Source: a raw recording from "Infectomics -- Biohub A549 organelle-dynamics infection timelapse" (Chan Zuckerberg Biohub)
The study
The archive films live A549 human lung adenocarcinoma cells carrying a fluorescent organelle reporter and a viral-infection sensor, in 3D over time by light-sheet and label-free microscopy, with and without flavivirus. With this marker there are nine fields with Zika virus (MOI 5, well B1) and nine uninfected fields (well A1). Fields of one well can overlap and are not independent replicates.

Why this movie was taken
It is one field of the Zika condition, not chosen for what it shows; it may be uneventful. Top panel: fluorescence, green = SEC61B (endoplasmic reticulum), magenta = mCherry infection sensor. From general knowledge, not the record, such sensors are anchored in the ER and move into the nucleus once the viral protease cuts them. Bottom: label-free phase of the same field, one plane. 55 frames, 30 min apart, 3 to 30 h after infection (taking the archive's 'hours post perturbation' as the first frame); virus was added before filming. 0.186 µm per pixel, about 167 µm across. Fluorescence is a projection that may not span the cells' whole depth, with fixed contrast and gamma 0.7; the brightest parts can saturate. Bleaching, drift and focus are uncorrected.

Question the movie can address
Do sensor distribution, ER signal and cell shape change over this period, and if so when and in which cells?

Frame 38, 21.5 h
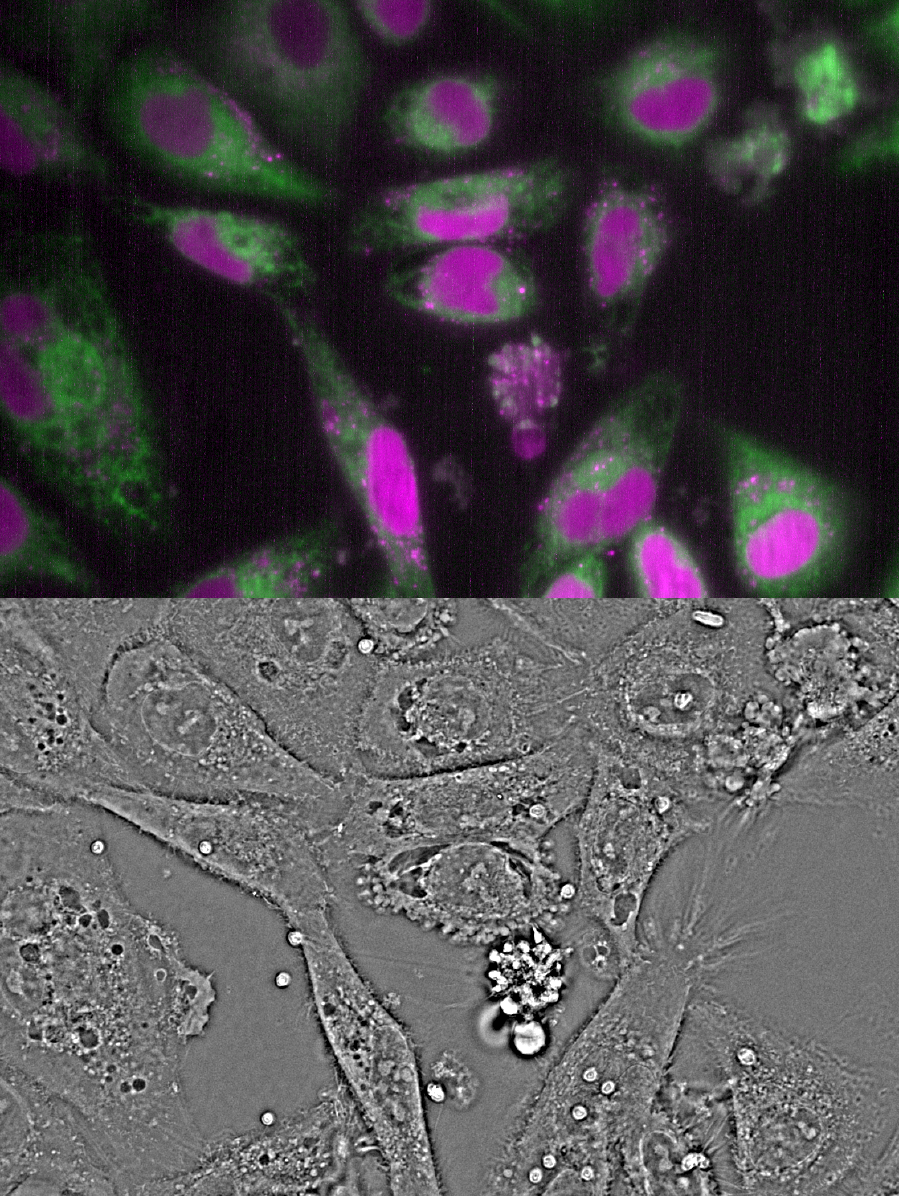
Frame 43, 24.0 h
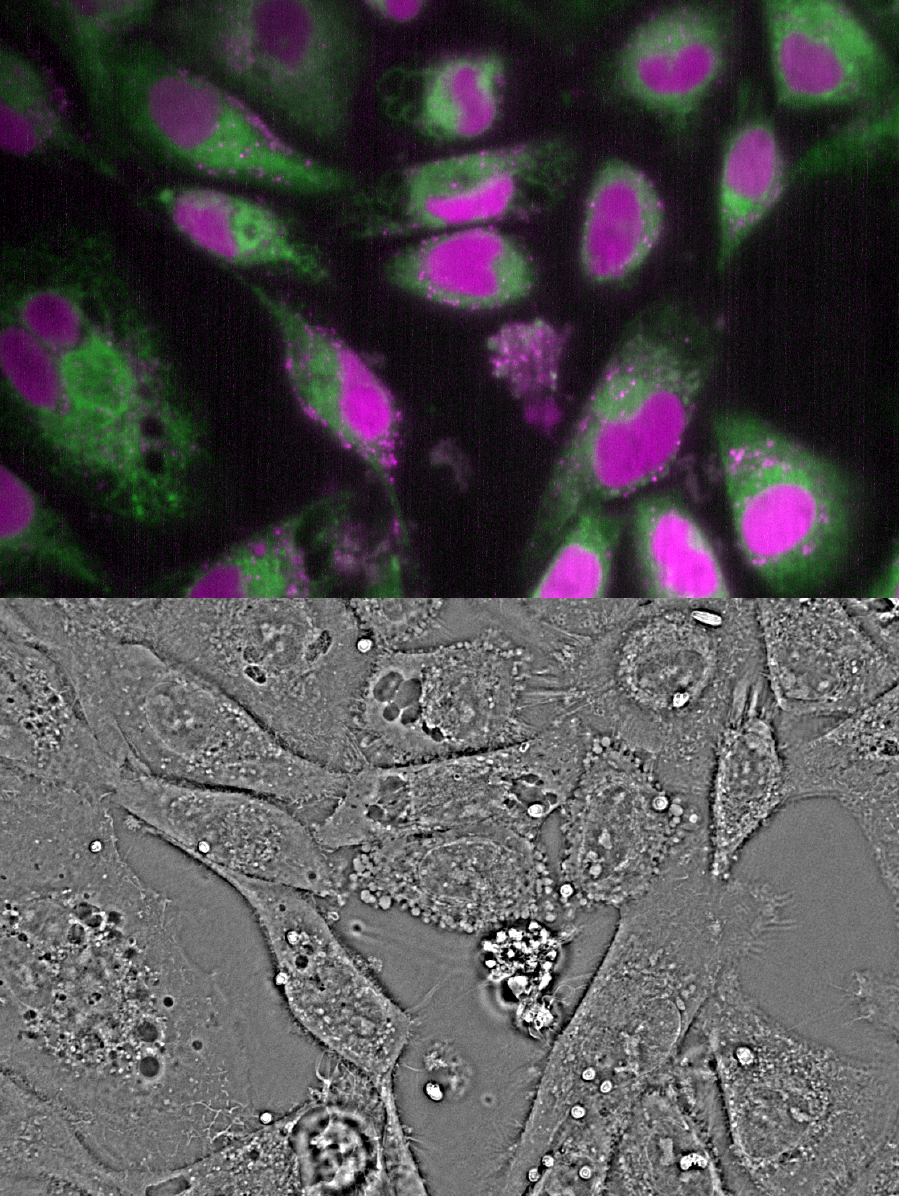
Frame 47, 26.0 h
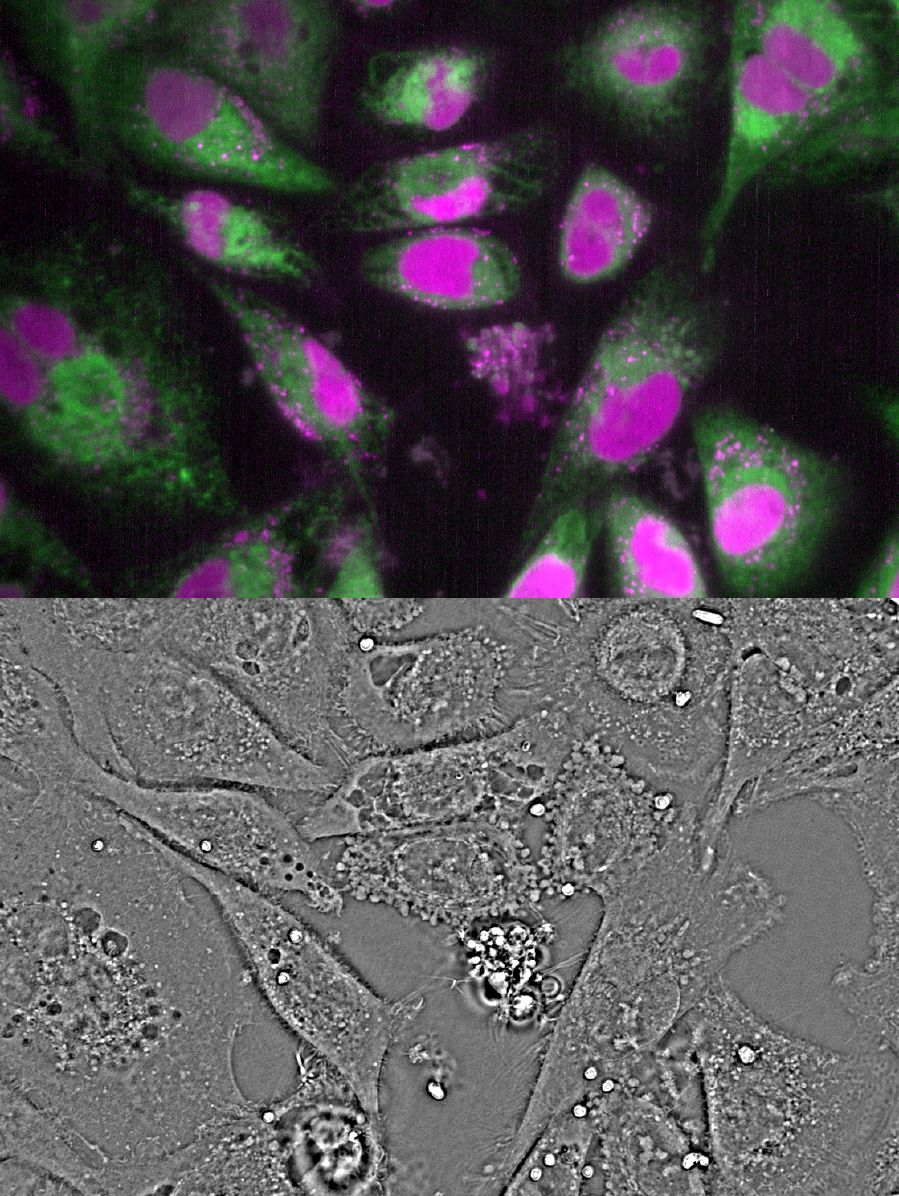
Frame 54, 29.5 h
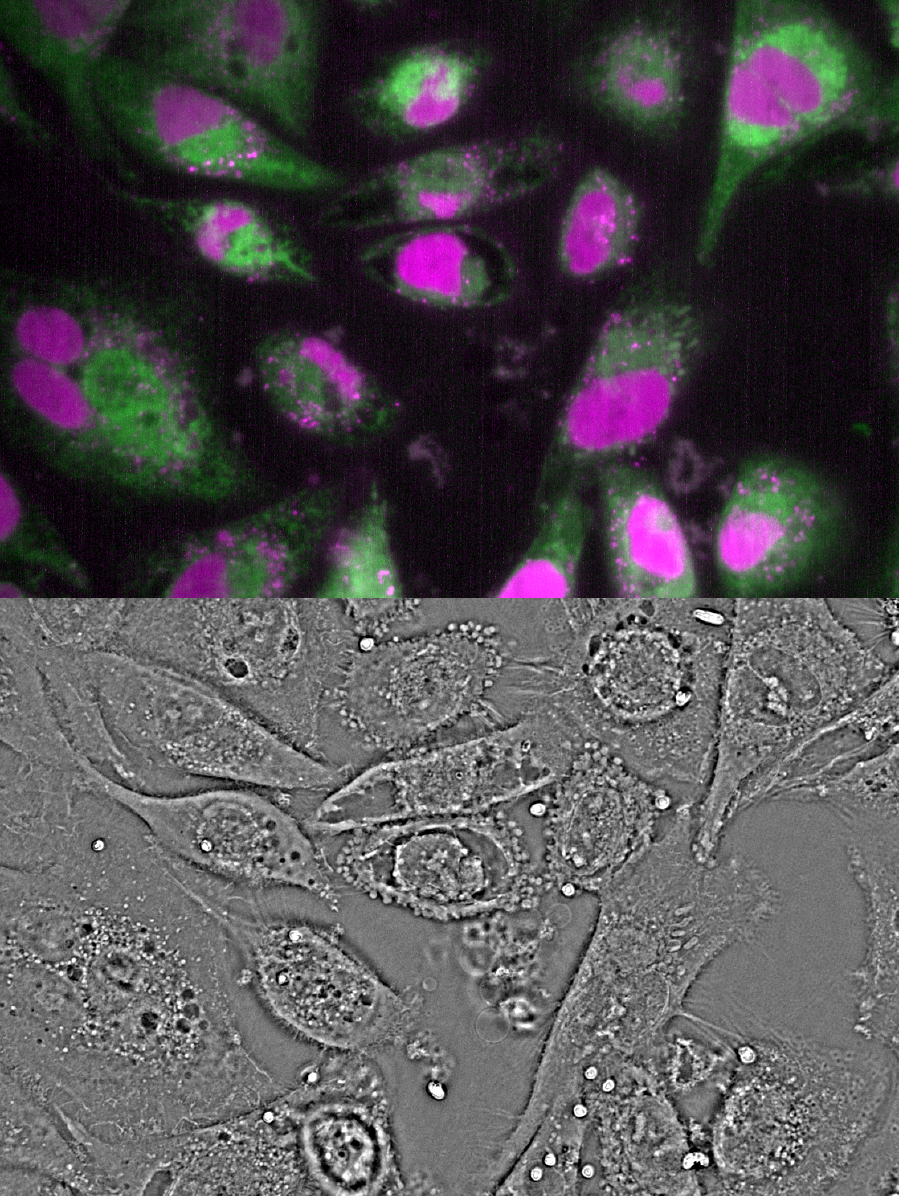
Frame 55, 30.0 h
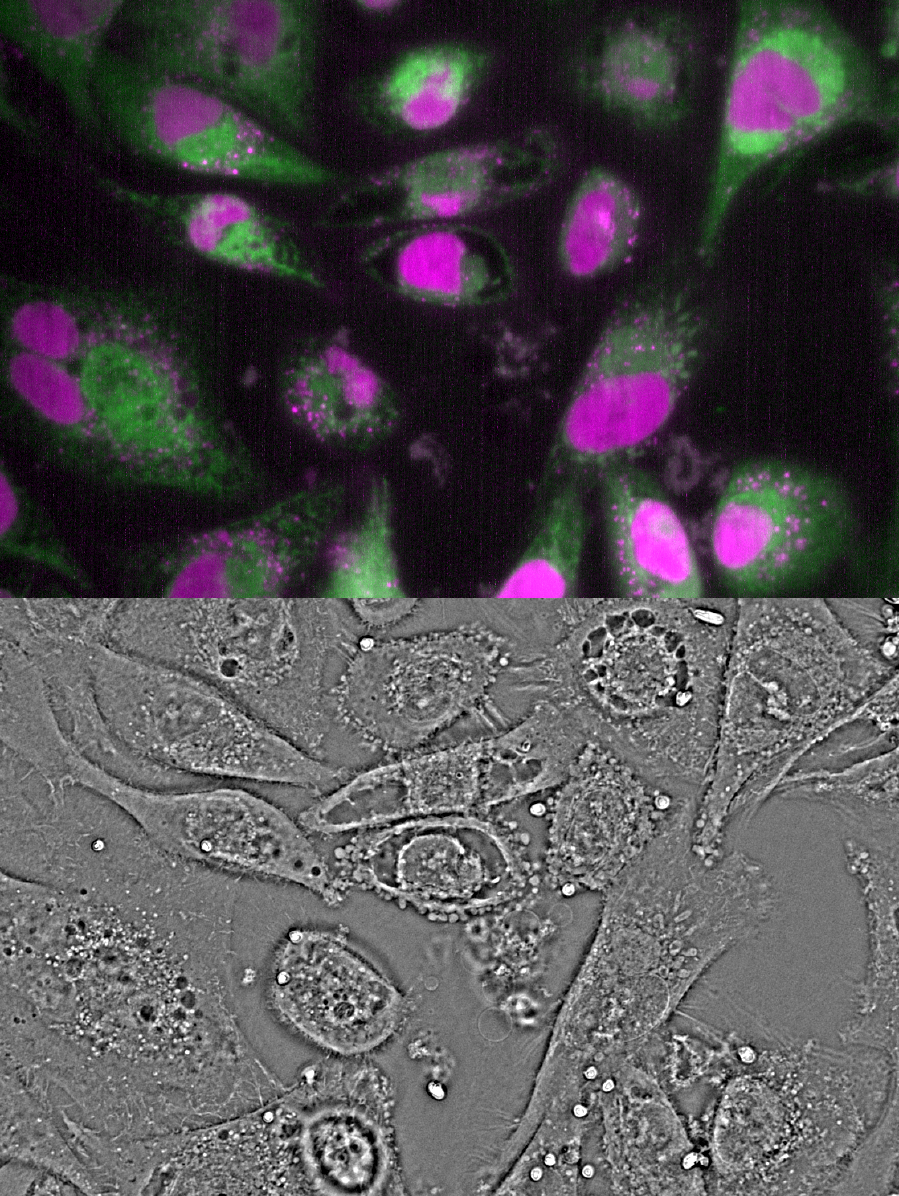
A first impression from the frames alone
Nucleus and its docked ER mass separate as one unit from the peripheral cytoplasm across a SEC61B-free crescent. Frames: from about 26.5 h a dark crescent sharpens around the nucleus and around the SEC61B body in its notch. A thin outer shell of SEC61B remains. The nucleus stays bright and the outline stays intact to 30 h, and similar clefts opened at 19 to 23 h and closed. The space does not open between nucleus and ER mass, so those two seem mechanically joined while both come away from the rest of the cytoplasm. Known: Zika is reported to cause ER-derived vacuolation and perinuclear ER compartments. Inference: one compartment swells along a cage-like boundary around the nucleus and ER mass, or the perinuclear core contracts. Reversible opening would be unusual for terminal paraptosis.

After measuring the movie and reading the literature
Vacuoles surround the nucleus and docked ER
In three Zika-infected lung cells from three fields of one well, clear spaces opened around the nucleus and the dense clump of endoplasmic reticulum beside it, while those two stayed together and an outer rim of cytoplasm remained; what makes the spaces is untested.

Tests that would settle the cause (membrane and viral markers, cage disruption, z-stack) cannot be run on these movies, and the SEC61B measurement did not confirm the earlier reversal.

What is seen is solid. From 26.5 to 30 h the lower central cell develops SEC61B-free spaces around its nucleus and around the ER body in the nuclear notch, while a thin outer SEC61B rim remains. Label-free phase shows the same outline. Cleft signal falls to background while the shell persists. The contact between nucleus and ER mass never empties at this resolution, measured in this one cell.

Similar spaces bound a nucleus-ER core in one cell each of two other infected movies, giving 3 cells in 3 of 4 infected movies including this one. Two uninfected movies showed none by eye in sampled frames. All infected fields share one well, and so do the controls, so this is not evidence of cause. A cell with no visible sensor also vacuolated, away from its nucleus.

The spaces are better described as vacuoles than as one tear. In B_1_002001 separate vacuoles appear and fuse into a crescent; that sequence was resolved in 1 of 3 cells. In the main cell, late nuclear shrinkage of 18% also contributes, but the 19-23 h phase clefts occurred without it.

Reversal is uncertain. In phase, 2 of 5 followed cells lost their spaces in the imaged plane and 1 reopened. Neighbours stayed sharp, which argues against global defocus. However, SEC61B in the left sector was as low after closure as before, nuclear signal rose and the cell moved around then, and the B_1_002001 cell did not close by f50 and appears to have become debris by 30 h.

Could processing make it? The fluorescence projection and gamma can hide material above or below, so the crescent may not be closed in 3D and apparent contact may be overlap. They cannot explain the matching boundary in the separate phase plane. That plane can, however, make a moving vacuole seem to close. Thirty-minute sampling hides how closure happened.

The nearest opened paper shows caged replication vesicles and nucleus as a unit in Zika-infected A549 cells. Zika vacuolation is known, but its main paper was unavailable. The record reports neither. What may be new is the live geometry in 3 cells. The "mechanically joined" claim stays an inference.

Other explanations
1. Core contraction alone, about 12% (a contributor in main is likely). For: nucleus 133 to 109 um2 and inner edge retreats about 1.5 um with the shell in place. Against: phase clefts at 19-23 h existed while nuclear area was 128-141 um2 and not falling; separate vacuoles fuse in B_1_002001.
2. Dilated nuclear envelope or ER cisterna as membrane source: about 30% within the lead explanation, unresolved. For: spaces abut the nucleus. Against: others lie at cell ends. Endolysosomal or macropinocytic origin equally untested.
3. Overlying neighbour, focus or display artefact for the late crescent: about 3%; two modalities, many frames, 3 cells. For the reversal alone, movement in depth is a serious rival, about 40%.
4. Vacuolation from light, stress or culture, not virus: about 15%. For: the sensor-dark cell vacuolated. Against: 0 of 2 control movies by eye, but those share one well and show only small round dark bodies.

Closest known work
Nearest opened: PMC13288479. In ZIKV/WNV-infected A549 cells and neural progenitors, replication vesicles and modified ER cluster on one side of the nucleus in a vimentin cage, with a microtubule cage around vesicles and nucleus together by 24 hpi. Same: cell line, virus, time, one-sided mass and nucleus as a unit. Differs: stained samples; my word search (including vacuole) returned no vacuole or cleft.
PMC10754076 (opened): live imaging of ER concentrating into perinuclear compartments in ZIKV cells. Same: docked ER mass. Differs: no surrounding vacuoles in passages read; convergence there is microtubule independent, unlike PMC13288479.
PMC7508361 (opened): ZIKV paraptosis-like vacuolation in human myoblasts. Same: vacuoles. Differs: cell type, no live crescents in passages read.
PMC5470047 (Monel et al. 2017; unavailable, a check, not read): massive ZIKV vacuolation; probably nearest, so novelty against it is unchecked.
PMC9555206, PMC12968617, PMC13517270: search openings only.
Left as possibly new: the live geometry, vacuoles around an intact nucleus-ER core, in 3 cells; and possible loss and return of such spaces in 1 cell.

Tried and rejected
Two automatic vacuole detectors failed their positive controls, missing the crescents in main f55 and the other4/other5 f38 examples; the first also gave sizeable detections in controls (up to 145 um2 in other9). Neither is used; the control comparison is by eye. First segmentation fused neighbouring nuclei and was replaced. A check's valley picking found exterior or interior points in most frames before 29 h, so only 29-30 h values are used. Global defocus at 23.5 h is not supported, but local depth change is not excluded. SEC61B test of closure came out negative. Nearest vacuolation paper unavailable. Only 1 call remained at review, so no further test could be run before filing.

